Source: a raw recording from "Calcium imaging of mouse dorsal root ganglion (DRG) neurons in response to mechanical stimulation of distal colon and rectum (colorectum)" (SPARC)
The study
The authors record which DRG neurons respond to mechanical and chemical stimulation of the attached distal colon and rectum (colorectum), and where they lie in thoracolumbar and lumbosacral ganglia. Colorectum, spinal nerves and T12 to S1 DRGs are kept ex vivo in Krebs solution at 32-34°C.

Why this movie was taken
It is one of many routine recordings across ganglia, mice and stimuli, not chosen for what it shows. It films the S1 ganglion of a 16-week female, zymosan group. VGLUT2 neurons express GCaMP6f (brighter when calcium rises); only a small share of a ganglion's neurons serve the colon. The file name suggests graded distension (steps from 15 to 60 mmHg), which is not certain; onset times are not recorded. Top: widefield fluorescence, reduced in size. Bottom: same field, aligned, each spot's rise over baseline relative to its surroundings (black none, white 4%), lightly smoothed; whole-field changes are hidden, and focus shifts, movement, debris or dust can light it up. 175 frames, about 35 s (timed from this mouse's other recordings), one in 12 kept, so brief events can be missed. Scale not recorded.

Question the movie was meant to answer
Do any neurons in this ganglion change their calcium signal during the recording, and if so which, when and for how long?

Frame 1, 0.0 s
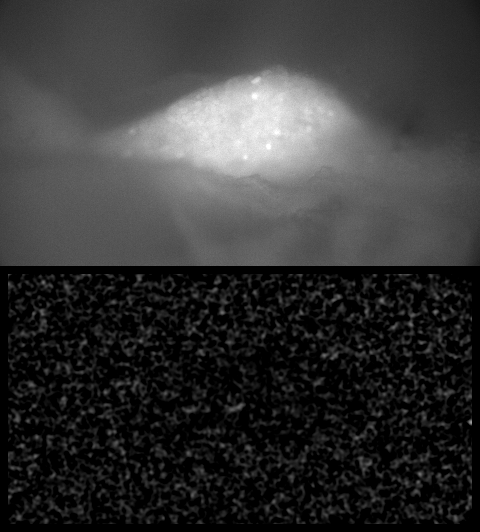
The S1 ganglion holds the cell bodies of sensory neurons, each with one axon branch running to the periphery and another to the spinal cord. At this level some peripheral branches reach the distal colon and rectum, mostly through the pelvic nerve in mice. When the gut wall stretches, mechanically gated channels in the endings depolarise them, and spikes travel up the axon. A spike that invades the soma opens voltage-gated calcium channels, and GCaMP6f bound to that calcium brightens within tens to hundreds of milliseconds, then decays as calcium is pumped out or buffered. The recording therefore probably asks which few somata report colorectal distension, and at what point in the steps. Zymosan, an inflammatory yeast extract, can sensitise such afferents in other work, but one recording cannot test that.

At this moment the ganglion looks quiet. Densely packed, rounded VGLUT2-lineage somata fill its swollen middle, which tapers toward the nerve or root. A few somata stand out, but steady brightness could mean high reporter expression, raised resting calcium or an injured cell, so it is not evidence of firing. The change map shows only noise and a faint streak within the ganglion that is not soma-shaped, so no neuron has convincingly risen above baseline yet.

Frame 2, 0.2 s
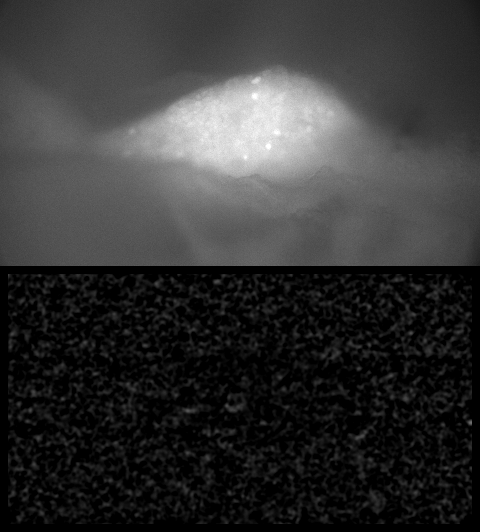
The ganglion stays quiet over this fifth of a second. No VGLUT2 soma gains calcium convincingly, and the brightest cells keep their brightness and positions, as expected if they differ in GCaMP6f expression or resting calcium rather than in ongoing firing. GCaMP6f would probably have begun to brighten had a strong burst of spikes reached a soma early in this interval, though a single spike, or a cell deep in the scattering tissue, could go unseen.

The faint streak noted earlier in the lower middle of the ganglion now looks more like a weak ring, wider than the distinct somata. A similar faint round patch lies outside the ganglion, where no sensory somata are visible, so both are more likely out-of-focus dust or slight movement than neurons responding. With the stimulus onset unknown, this quiet could simply be the baseline before distension.

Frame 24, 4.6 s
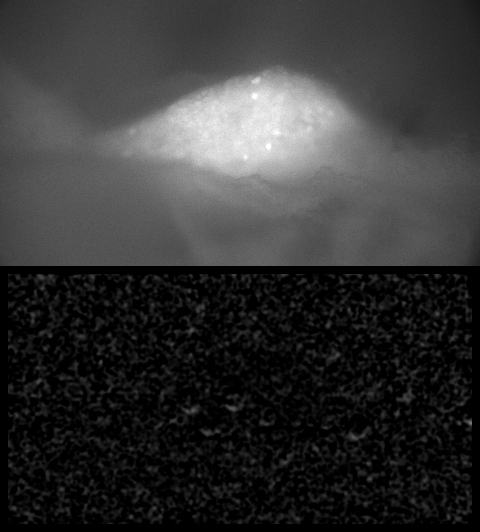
No VGLUT2 soma shows a convincing calcium rise over these four seconds, so the ganglion still looks at rest. A sustained volley from stretched gut would probably keep adding calcium and hold a whole soma above baseline for a second or more. Instead, the change map shows only thin crescents that stay at the same places, waxing and waning without building. One lies at or beyond the lower margin, where no somata are distinct. The ganglion itself holds still to within a few hundredths of a soma width, so the crescents are best read as fixed dust seen against a baseline that includes other tissue positions.

A faint patch flickers in the upper ganglion, toward the blunt end, at about 1.0 s. It lasts about half a second in the smoothed map and lies beside an equally deep dark spot, which fits a small object shifting sideways better than a soma filling with calcium.

The quiet and the stillness fit a baseline before distension, though few or none of the visible cells may serve the colon.

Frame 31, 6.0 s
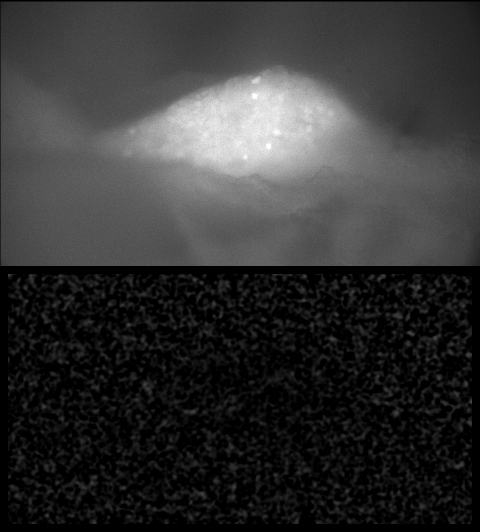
The ganglion begins to move, although no VGLUT2 soma gains calcium. From about 5.7 s it slides toward its crest, and the thin crescents in the lower ganglion and at its margin fade together as it does so. Separate neurons clearing calcium after firing would more likely fade each at its own pace and as whole somata, so the crescents are probably fixed dust.

The movement may carry biological information. A colorectum that starts to fill would probably pull on the nerves still attached to the ganglion, so this could be the first mechanical sign of a distension step. A change in the bath or a knock could do the same, and one small shift cannot decide.

A very faint patch appears near the upper edge of the tapering end. It has no soma outline and coincides with the shift, so movement is the likelier cause. If a neuron there had begun to fire, its signal should build into a rounded soma and persist.

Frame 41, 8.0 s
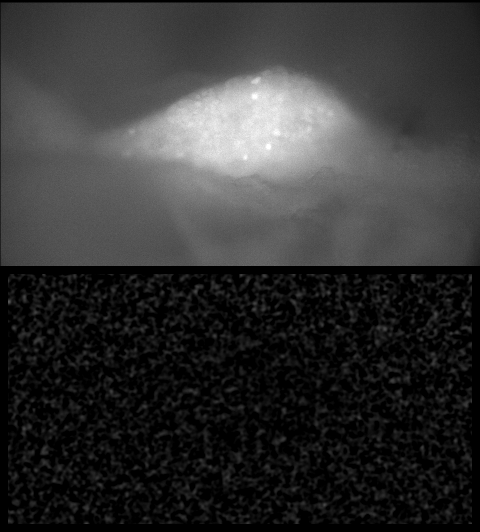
The ganglion is now held out of place, about a quarter of a soma width toward its crest, and it stays there to 8.0 s. If filling of the colorectum is pulling on the attached nerves, the gut is probably under pressure during this hold. No VGLUT2 soma answers with a calcium rise that builds and persists, so any low-threshold stretch afferents in view are silent, too weakly active to detect or out of focus.

The faint patch near the tapering end does not develop into a rounded soma and is lost in the noise, as expected if movement produced it. An equally weak, diffuse patch in the upper middle of the ganglion lasts about half a second and is gone by 7.0 s. A brief transient in a deep cell could look like this, but it barely exceeds the noise.

Faint arcs appear in mid-ganglion, now on the opposite side of the sites where crescents lay before the shift. A fixed object would swap sides in this way when the tissue slides past it, whereas a firing soma would not.

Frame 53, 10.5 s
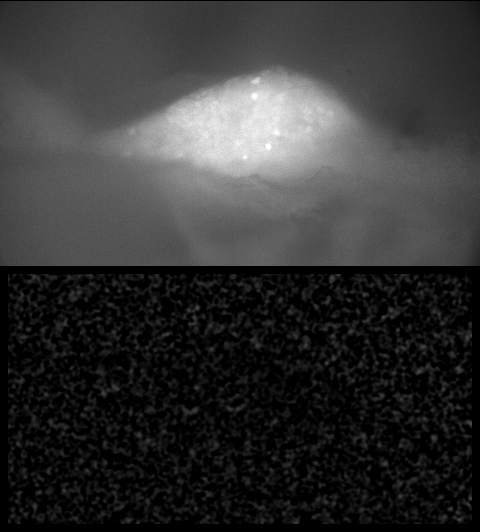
The ganglion stays displaced until about 10.3 s and then slides back within half a second. The hold has lasted a little under five seconds. Published work on this kind of preparation distended the colorectum in 5 s steps of 15, 30, 45 and 60 mmHg (PMC6513768), so a pressure step that tugs on the nerves and then releases them is a reasonable, though unproven, explanation.

No VGLUT2 soma gains calcium in a way that builds or lasts during the hold or at its release. The faint mid-ganglion arcs do not grow into rounded somata, and as the tissue returns by 10.5 s only short curved streaks remain, back where the first crescents lay. Movement past fixed dust explains this better than firing.

The silence is not absolute. Out-of-focus glow from the many labelled somata adds to each cell's baseline, so a few spikes in a deep neuron would give only a tiny fractional rise. A strong, sustained discharge from a superficial low-threshold afferent should probably still show.

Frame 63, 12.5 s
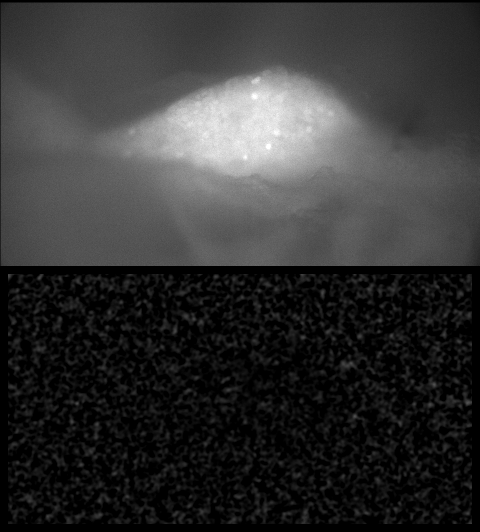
The ganglion rests at its starting place for about a second and a half, then from about 12.2 s slides toward its crest a second time. A repeat of the same excursion after a short pause is what stepped distension, pulling on the nerves at each step, would probably produce. It makes a chance knock less likely.

No VGLUT2 soma shows a calcium rise that builds or lasts. The familiar crescents return in the lower ganglion from about 10.7 s. Another, just beyond its lower margin near the blunt end, is clearest around 11.5 to 11.9 s, and all are gone by 12.5 s as the tissue moves. Neurons with separate inputs would not be expected to switch off together, so fixed dust explains them best.

At 12.5 s a faint, ragged patch appears at the upper shoulder of the blunt end. A superficial neuron starting to fire could look like this at first, but it barely exceeds the noise, arrives with the shift and sits on the ganglion's steep brightness edge. A real response should persist and round into a soma.

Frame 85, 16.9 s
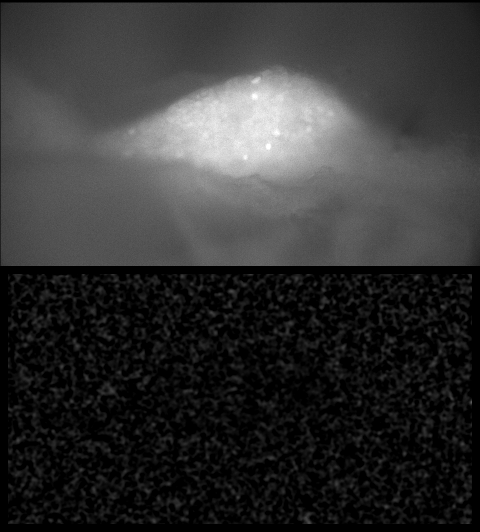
The ganglion is held out of place a second time, from about 12.3 to 16.9 s, slightly farther than in the first hold. If this is the second distension step, the colorectum has now been stretched for more than four seconds at what would be a noxious pressure. Even so, no VGLUT2 soma gains calcium in a way that builds or lasts.

The ragged patch at the shoulder of the blunt end is gone by 13.3 s and never rounds into a soma. At 12.9 s a weak bright spot beside a darker one appears briefly in the upper ganglion, which suggests a small object shifting as the tissue moved.

A weak patch at 14.7 s, near two of the bright somata in the lower middle of the ganglion, is lost by 15.5 s. A brief discharge is possible, but it lies on one edge of a faint ring around a bright soma. Another near-noise patch at 16.9 s, by the upper margin of the tapering end, would have to persist to count.

The lower crescents are absent because the tissue is steadily displaced, with weaker upper arcs in their place.

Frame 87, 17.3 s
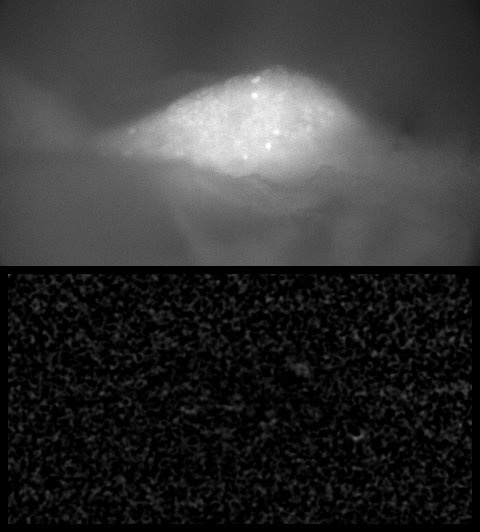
The ganglion slides back to its resting place at about 17.0 s, ending a second hold of nearly five seconds. Such a release would be expected if colorectal pressure fell and the pull on the nerves eased. With it a possible neuronal signal appears in the upper ganglion, toward the blunt end, but no VGLUT2 soma has yet shown a convincing calcium rise.

The diffuse patch is absent at 16.9 s, present at 17.1 s and still in place at 17.3 s. GCaMP6f in a firing neuron could rise that fast, and a deep soma blurred by scattering could look this broad. Against that, the patch is only about 1% above its usual brightness and has a neighbour that darkens by as much at the same moment. Calcium entering one soma should not dim the tissue beside it, whereas a small object that shifts sideways would.

A crescent just beyond the lower margin returns with the shift, so movement remains the likelier cause. A patch that outlasts the crescent would favour a neuron. The near-noise patch by the tapering end is already gone.

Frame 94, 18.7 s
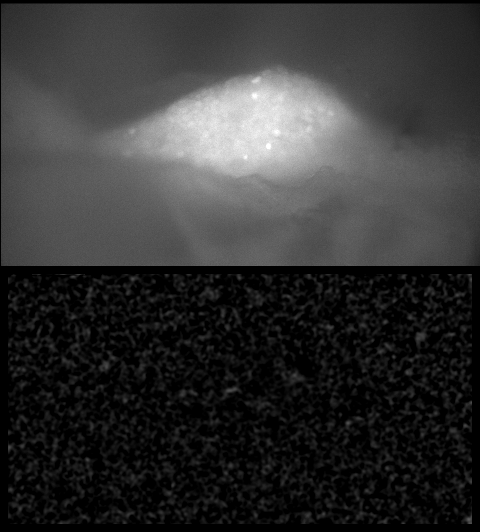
The ganglion rests for about a second and a half and then, at 18.6 s, is displaced a third time and farther than before. Larger excursions after equal pauses fit stronger distension pulling harder on the nerves, although the pressure itself is not recorded. No VGLUT2 soma shows a calcium rise that builds or lasts.

The possible signal in the upper ganglion now looks like movement rather than a firing neuron. The patch fades by 17.5 s and is lost in the noise by about 17.9 s, while the crescent beyond the lower margin lasts until about 18.3 s, so the patch fails the test set earlier. Fading within a second does not exclude a very brief discharge, because GCaMP6f can decay fast after a few spikes, but it does exclude a sustained response.

At 18.7 s a bright and a dark spot reappear at nearly the same site with their places exchanged, so the tissue that had brightened is now dark. A firing soma should brighten in place, whereas an exchanged pair is expected when a small object swings to and fro as the ganglion moves.

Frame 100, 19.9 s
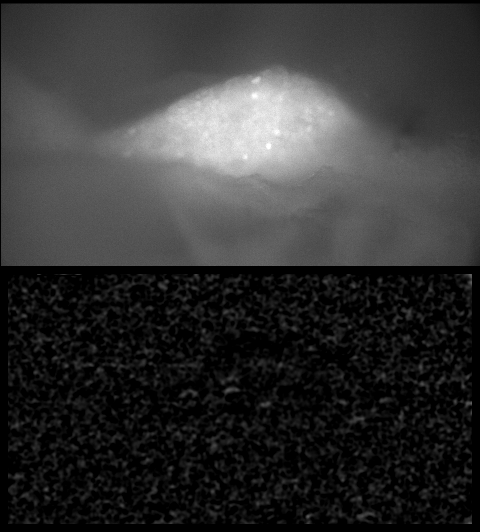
The ganglion is held farther from rest than in either earlier hold, by nearly half a soma width. If colorectal pressure is rising step by step, higher-threshold stretch afferents should now be recruited. Still no VGLUT2 soma gains calcium as a rounded, growing signal, and the weak patch in the upper ganglion is gone by 18.9 s.

Two arcs in mid-ganglion sharpen by 18.9 s and are still present at 19.9 s. That duration could suit a train of spikes, but calcium filling a soma should light the whole cell. These stay thin and curve the same way, and another streak brightens well outside the ganglion, where no somata are visible. Fixed dust displaced relative to the tissue explains this shared shape better than neurons with separate inputs, and the arcs are sharper here because the tissue has moved farther.

The focus of the somata holds through the shift, so a strong response in a cell seen sharply should not have been lost to blur. Any responding colorectal afferents remain undetected.

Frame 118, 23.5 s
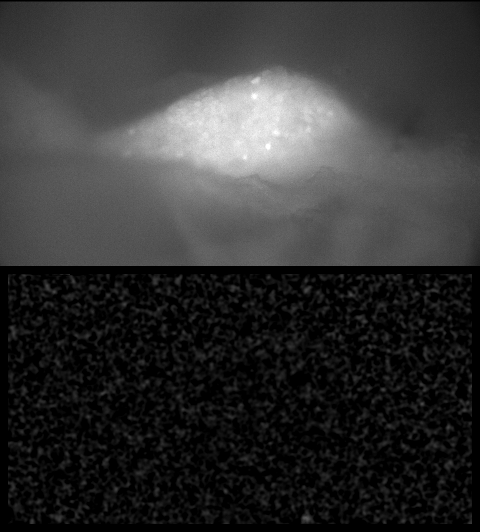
The third hold lasts until about 23.4 s, again close to five seconds, and then the ganglion slides back. No VGLUT2 soma shows a calcium rise that fills the cell and builds, during the hold or at its release. For a stretch afferent with its soma in focus, this would have been a long stimulus.

The two mid-ganglion arcs persist for the whole hold, which would be long enough for sustained firing, but their shape and ending argue against it. They stay thin and similarly curved, then are lost together by 23.5 s as the tissue returns, along with a small patch at the recurring site just beyond the lower margin near the blunt end. GCaMP6f in a neuron that had fired for seconds would probably decay gradually, and firing should not depend on tissue position. Movement against fixed dust remains the best explanation. Any responding colorectal afferents remain undetected.

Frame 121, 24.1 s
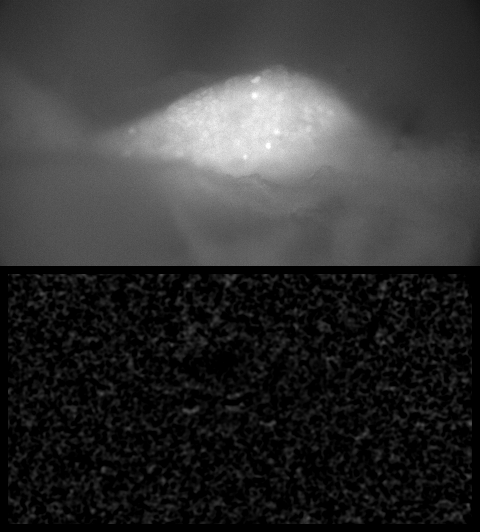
The ganglion settles back near its resting place by 23.9 s, and no VGLUT2 soma gains calcium as a filled, rounded signal. Its return stops slightly short of the start, as tissue under repeated pull might, though the difference is well under a tenth of a soma width.

Arcs are again clear in mid-ganglion by 23.7 to 24.1 s, but they lie on the opposite side of the sites lit during the hold. A crescent near the lower margin, toward the blunt end, returns with them, and a short streak becomes clear between the two sites. Arcs that change sides each time the tissue moves fit fixed dust better than several neurons restarting together.

At 23.9 s a dark spot lies just above a brighter one in the upper ganglion, where paired spots appeared at earlier shifts. By 24.1 s the map shows a broader dark zone nearer the tapering end. Calcium falling in particular cells would not jump between places, so neither dark area is good evidence about neurons.

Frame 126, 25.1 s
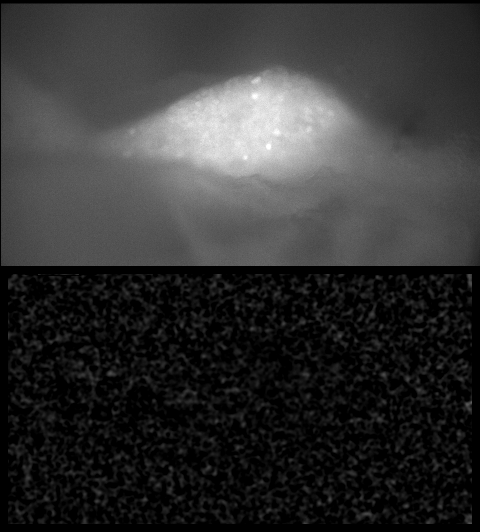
The ganglion stays at rest until 24.9 s and then, by 25.1 s, is displaced a fourth time, the farthest yet. A fourth excursion, after another pause of about a second and a half, fits the last of four distension steps. No VGLUT2 soma shows a calcium rise that fills the cell and lasts.

The clearest change is a round shadow, about a third of the ganglion's length across, that dims the tissue by 1 to 2%. It enters over the upper margin at 24.3 s, drifts toward the tapering end and is almost gone by 25.1 s. It crosses while the ganglion is still, and glows where it lies just outside the margin. A wave of falling calcium would have to sweep through many separate neurons and could not extend beyond the ganglion, so an out-of-focus particle drifting in the bath is much likelier.

A patch in the upper ganglion toward the blunt end appears at 24.3 s and is gone by 24.7 s, beside a dark partner that exchanges places with it compared with 23.9 s. The mid-ganglion arcs change sides by 25.1 s as the tissue moves.

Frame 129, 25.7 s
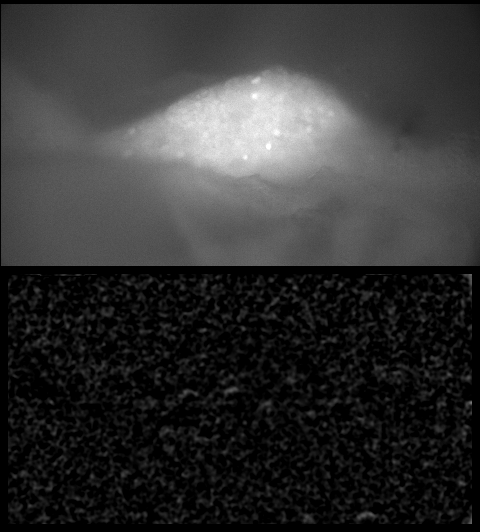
The ganglion is held about half a soma width from rest, the largest displacement so far. If this is the strongest distension step, both low- and high-threshold stretch afferents should be driven, yet no VGLUT2 soma gains calcium as a filled, rounded signal.

The two mid-ganglion arcs are on the side seen during the third hold by 25.3 s, the one nearer the crest again as a stacked pair, and keep their strength to 25.7 s. A similar crescent strengthens far below the ganglion, where no sensory somata are visible. That serves as a useful control, because a source without neurons produces the same curved shape, so movement against fixed dust still explains the arcs better than several neurons restarting in one step.

A short streak near a bright soma in the lower middle of the ganglion never fills the cell, and a weak paired spot flickers again in the upper ganglion at 25.7 s. The somata stay equally sharp, so loss of focus does not account for the silence. Any responding colorectal afferents remain undetected.

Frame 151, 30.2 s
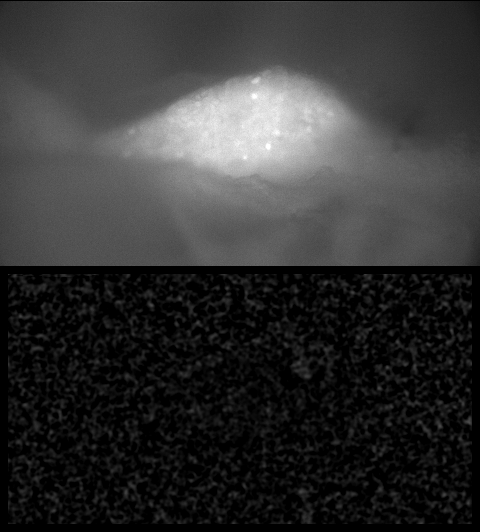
The fourth hold lasts until about 30.1 s and the ganglion then slides back, five seconds after it was displaced. No VGLUT2 soma gains calcium as a filled, rounded signal at any time in the hold. That is notable if pressure is at its highest, although S1 contributed only 8% of the colorectal afferents found in lumbosacral ganglia in earlier work (PMC6513768), so an S1 field without a responder would not be surprising.

The two mid-ganglion arcs last the whole hold, weaken at 30.0 s and are lost by 30.2 s together with the crescent far below the ganglion. A site without visible sensory somata thus keeps nearly the same time course, strengthening the case for movement against fixed dust. The site just beyond the lower margin, near the blunt end, is also gone by then.

At 30.2 s a diffuse patch, broader than the distinct somata, appears in the upper ganglion toward the blunt end, near where the 17 s patch arose. A deep colorectal afferent could look like this, blurred by scattering. But it again arrives with the release and has a darker spot beside it, so a shifting object is likelier.

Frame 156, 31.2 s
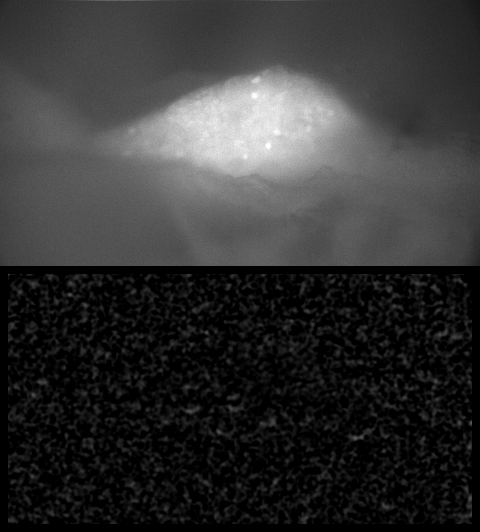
The ganglion is back at its resting place, and the patch in the upper ganglion toward the blunt end does not become a sustained response. It is strongest at 30.4 to 30.6 s, thins to a slanted streak by 30.8 s and is lost in the noise soon after 31.0 s. That fade alone could suit GCaMP6f releasing calcium after a brief discharge in a deep neuron, so a short response cannot be strictly excluded. However, a soma clearing calcium should dim without changing shape, whereas this patch narrows beside a darker spot about as deep as it is bright. The same pairing accompanied earlier shifts, sometimes with the spots exchanged, so a small object that swings and settles when the ganglion moves is much likelier.

Two mid-ganglion arcs appear from 30.4 s on the side they occupy whenever the tissue is at rest, and the site beyond the lower margin follows. A brief streak also appears beyond the blunt end at 30.4 to 30.6 s, where no somata are distinct. Each site thus follows tissue position rather than a separate neuron's firing. No colorectal afferent shows a rise after the release.

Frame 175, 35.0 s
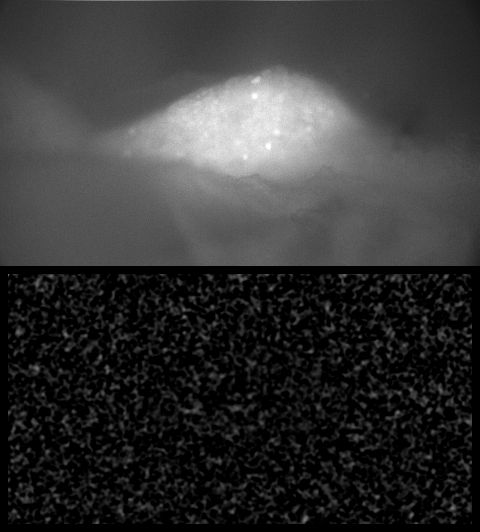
The ganglion stays in its resting place to the end of the recording, and no VGLUT2 soma gains calcium as a filled, rounded signal. The mid-ganglion arcs keep their resting-side shape from 31.2 to 35.0 s without spreading into whole cells. A small patch just below a bright soma in the lower middle weakens after 32.4 s. A brief discharge there is possible, but it lies on a ring around the cell whose lit side follows tissue position. The grainier map at 35.0 s extends beyond the ganglion, so it reflects noise rather than widespread firing.

Over about 35 s, then, the ganglion was displaced four times for nearly five seconds each, in increasing steps, as four rising distensions would probably pull it. No neuron followed those steps: among about 120 soma-sized spots, none rose by as much as 1% for a second. Afferents that responded may lie deep, outside the focal plane or in the neighbouring L6 ganglion, where most were found in earlier work (PMC6513768), and brief transients could fall between the frames kept. The recording cannot show whether zymosan altered sensitivity.

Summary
The S1 ganglion holds sensory neuron somata, a few of which probably serve the colorectum. Gut stretch should open mechanically gated channels in their endings. Spikes reaching a soma open voltage-gated calcium channels, and GCaMP6f then brightens the whole cell.

The ganglion was displaced toward its crest four times, at about 5.7 to 10.4, 12.2 to 17.0, 18.6 to 23.4 and 25.0 to 30.1 s, by roughly 0.3, 0.3, 0.45 and 0.5 of a soma width. Four holds of nearly 5 s in rising order match the published protocol of 15, 30, 45 and 60 mmHg in 5 s steps (PMC6513768). The colorectum was therefore very probably distended at these times and pulled on the attached nerves. The pressure itself was not recorded.

No VGLUT2 soma shows a filled calcium rise that builds and lasts, during the holds or after them. Thin arcs recur throughout and change sides with every displacement, including one outside the ganglion, so they are fixed dust. A patch in the upper ganglion, toward the blunt end, comes and goes mostly around the shifts, beside a dark partner that sometimes exchanges places with it. A round shadow crossing at 24.3 to 25.1 s is probably a drifting particle.

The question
No neuron can be named as responding, so no onset or duration can be given. The negative result carries some weight, because distension very probably occurred. Among about 120 soma-sized spots no rise reached 1% for a second; a 1.5% rise lasting 3 s would almost always have been seen, as would a brief 3% one. The three brightest somata reach the display limit, so for them the evidence is the change map alone. It shows no filled soma, whereas a T12 ganglion in a distension recording and an L6 ganglion in a shear-flow recording do show round, filled rises. The best candidate, the upper-ganglion patch (17.1 to 17.5 and 30.2 to 31.0 s), is about 1% bright and paired with an equal dark spot, so a moving object is much likelier. Single spikes and deep or out-of-focus responses could be missed. Few responders are expected in S1: in earlier work it held 8% of lumbosacral colorectal afferents, against 91% in L6 (PMC6513768).

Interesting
1. The ganglion's movement probably records the stimulus. Another distension recording of this ganglion and one from another mouse show the same four growing excursions, while a shear-flow recording of this ganglion shows one long, pulsing displacement. The timing is certain; that nerve traction causes it is a strong inference. Recording pressure with the images, or distending after cutting the nerve, would test it.

2. The silence under probable distension could mean that no stretch afferents lie in this focal plane, or that they fire only a few spikes. Imaging at several depths, using every frame and stimulating the pelvic nerve electrically would separate these.

3. A few somata stay much brighter than their neighbours (0.0 to 35.0 s). They could express more GCaMP6f, hold more resting calcium or be injured. A calcium-independent reference fluorophore, a viability dye and a depolarising potassium pulse at the end would help separate these.

